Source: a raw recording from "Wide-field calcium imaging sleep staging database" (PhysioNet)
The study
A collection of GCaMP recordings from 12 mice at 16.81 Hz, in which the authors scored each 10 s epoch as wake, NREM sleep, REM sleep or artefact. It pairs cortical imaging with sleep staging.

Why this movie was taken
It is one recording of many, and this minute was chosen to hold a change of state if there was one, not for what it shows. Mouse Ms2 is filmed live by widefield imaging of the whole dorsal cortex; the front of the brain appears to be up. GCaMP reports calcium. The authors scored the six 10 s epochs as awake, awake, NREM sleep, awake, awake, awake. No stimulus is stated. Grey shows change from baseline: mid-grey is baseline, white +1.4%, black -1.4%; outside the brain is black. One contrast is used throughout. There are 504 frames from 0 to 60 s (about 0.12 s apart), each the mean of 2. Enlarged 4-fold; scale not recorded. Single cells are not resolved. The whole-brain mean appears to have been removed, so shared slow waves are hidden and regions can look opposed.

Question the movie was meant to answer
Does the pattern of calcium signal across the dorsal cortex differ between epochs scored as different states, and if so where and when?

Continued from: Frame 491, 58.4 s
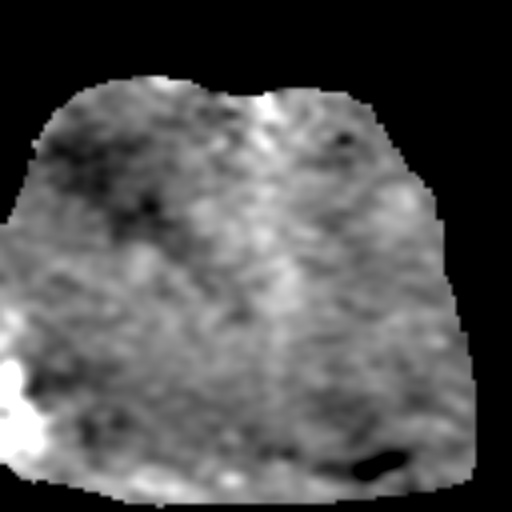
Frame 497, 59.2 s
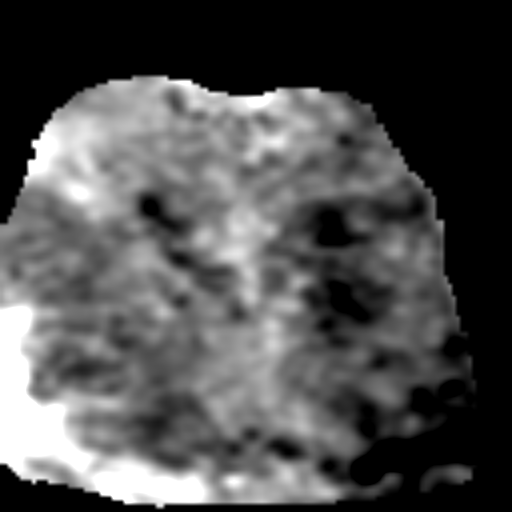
The mouse is probably moving, and displacement of its brain or its surface vessels now masks most of what the cortical neurons are doing. The diffuse anterolateral low lifts by 58.6 s, leaving a thin, branching dark track that runs from a fixed focus toward the midline and persists through 59.2 s. That shape is a surface vessel's, which strengthens the vascular reading of the 58.4 s band.

The posterior-lateral margins diverge steadily, one saturating along the rear edge while the other blackens, as a sideways shift or tilt would produce. Anterolateral cortex dims again at 58.9 s and is bright by 59.0 s, a flip that also suits motion better than firing.

Opposite sensorimotor cortex darkens in patches from 58.7 s, becoming black by 59.2 s; reduced firing or changed blood volume could contribute. In other mouse work movement activates cortex broadly, but mean removal would hide that here. Movement fits the awake score without proving it.

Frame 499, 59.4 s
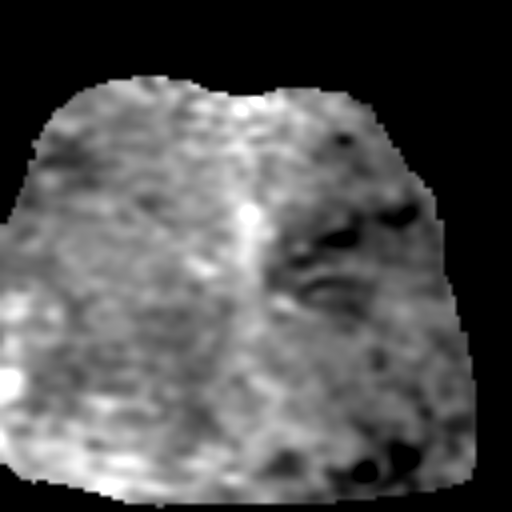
The brain is probably settling back toward its resting position, so the mechanical disturbance is easing faster than the cortical circuits can be read through it. Both posterior-lateral margins retreat from their extremes: the blackened one mostly by 59.3 s, leaving a few dark foci, and the saturated one mainly by 59.4 s. The vessel track breaks up and nearly vanishes over the same quarter second. A vessel whose contrast appears and disappears that quickly was probably shifted against its baseline image rather than slowly dilated. The midline becomes a bright streak, likely the sagittal sinus or its edge, and anterolateral cortex flips from bright to dark again, so some motion continues.

Opposite sensorimotor cortex stays low longest. Its rear black patch persists at 59.3 s, then thins to curved streaks by 59.4 s, while dark foci remain ahead of it. Those shapes suggest vessels, but the diffuse low around them could include reduced firing or raised blood volume. Nothing here separates wake from sleep.

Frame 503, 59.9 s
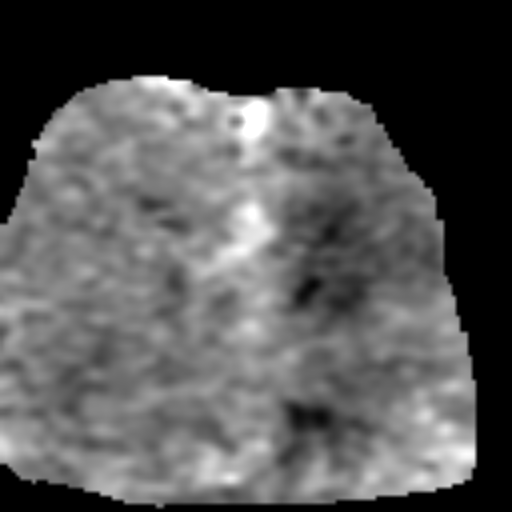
The brain probably shifts once more before settling, so my 59.4 s reading of an easing disturbance was premature. The sensorimotor cortex that had stayed low is crossed by a solid black oblique band from near the midline to its lateral edge at 59.5 s. The band thins at 59.6 s and is gone by 59.8 s, too abrupt and vessel-like to be firing alone. Behind it, dark foci merge into a looped, vessel-like cluster at 59.6 s, while the previously blackened lateral margin turns bright and the opposite margin fades from saturation. That exchange suggests the tissue swung back, perhaps as a movement reversed.

By 59.9 s most of the map is near baseline, but a diffuse low remains in that sensorimotor cortex, with small dark remnants. Its neurons may be less active than elsewhere, or extra blood may be absorbing light there.

Across the minute, the regional patterns overlap between wake and the one NREM-scored epoch; I saw no clear state signature, though a shared one would have been removed.

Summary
Dorsal cortex works here as linked sensorimotor and posterior networks, whose hemispheres are probably coupled through callosal and thalamic input. GCaMP reports their summed calcium relative to the brain mean.

Frontal-motor cortex was raised at first, in lopsided surges until 3.9 s. Sensorimotor cortex brightened on both sides at 6.6–8.0 and 12.3–13.4 s, outlasting its partner in one hemisphere's compact patch (8.6–8.7 s). That patch rose again at 14.9 s and, spanning the wake-to-NREM boundary, from 19.1 to 20.3 s. In the NREM-scored epoch parietal cortex rose on both sides as frontal cortex fell (22.1–22.5 s).

The patch averaged about +0.4% until 28.5 s, crossed baseline between 29 and 32 s, averaged about -0.5% until 55.4 s, and let go at 55.5 s. Most of this is slower than ten seconds, so lost drive and blood volume are both possible. Quicker dips ride on it (39.2, 49.3, 52.8 s), often with posterior cortex raised. A flicker of about 0.1%, partly near 3.3 Hz, runs through every epoch and could be breathing, pulse or neural.

After 58.2 s shifting vessel tracks and edge reversals indicate probable brain movement, leaving patchy lows that cannot be read as firing alone.

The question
Regional patterns do differ between epochs, but by elapsed time more than by score. The 10 s average maps of the first two wake epochs are alike (correlation 0.82), as are the fifth and sixth; early and late wake maps are weakly opposed (-0.1 to -0.4). The NREM map lies between its neighbours (0.59 with the wake epoch before, 0.51 with the one after). Its parietal rise with frontal low resembles other mice, in which somatosensory cortex was more active in NREM and motor cortex in wake (PMC9653484), but it recurs in wake at 30.3–30.9 s. The patch crosses the 20 s boundary unbroken. Near 30 s sensorimotor cortex does change, from raised to low, over about three seconds. That is not reproduced: in Ms2_fc11, same mouse and score order, it rose after the NREM epoch. One NREM epoch and 10 s scoring limit the comparison, and mean removal would hide shared slow waves.

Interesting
First, the compact patch raised at 12.9 and 19.9 s occupies almost exactly the place that is lowest at 50.5 and 54.2 s. One circuit may swing both ways around the brain mean, perhaps with body-part input or arousal. I am sure of the overlap, less of its cause. Mapping limb and trunk responses, restoring the global signal and correcting for blood absorption would test it.

Second, sensorimotor level drifts over tens of seconds and changes near the end of the NREM-scored epoch. It could follow arousal, blood volume or slow baseline error. My confidence that it marks awakening is low: in Ms2_fc11 the sign is opposite, and in Ms2_fc6 sensorimotor cortex is low through NREM and REM. Aligning many transitions with EEG, EMG and pupil size would test it.

Third, hemispheric coupling may loosen in NREM. The compact patch and its mirror site correlate least in that epoch (0.42, against 0.61–0.87 in wake), yet the medial sensorimotor pair does not (0.73, against 0.66–0.87). Slow drift raises some wake values, so confidence is low. Many NREM epochs, haemodynamic correction and callosal silencing would test it.

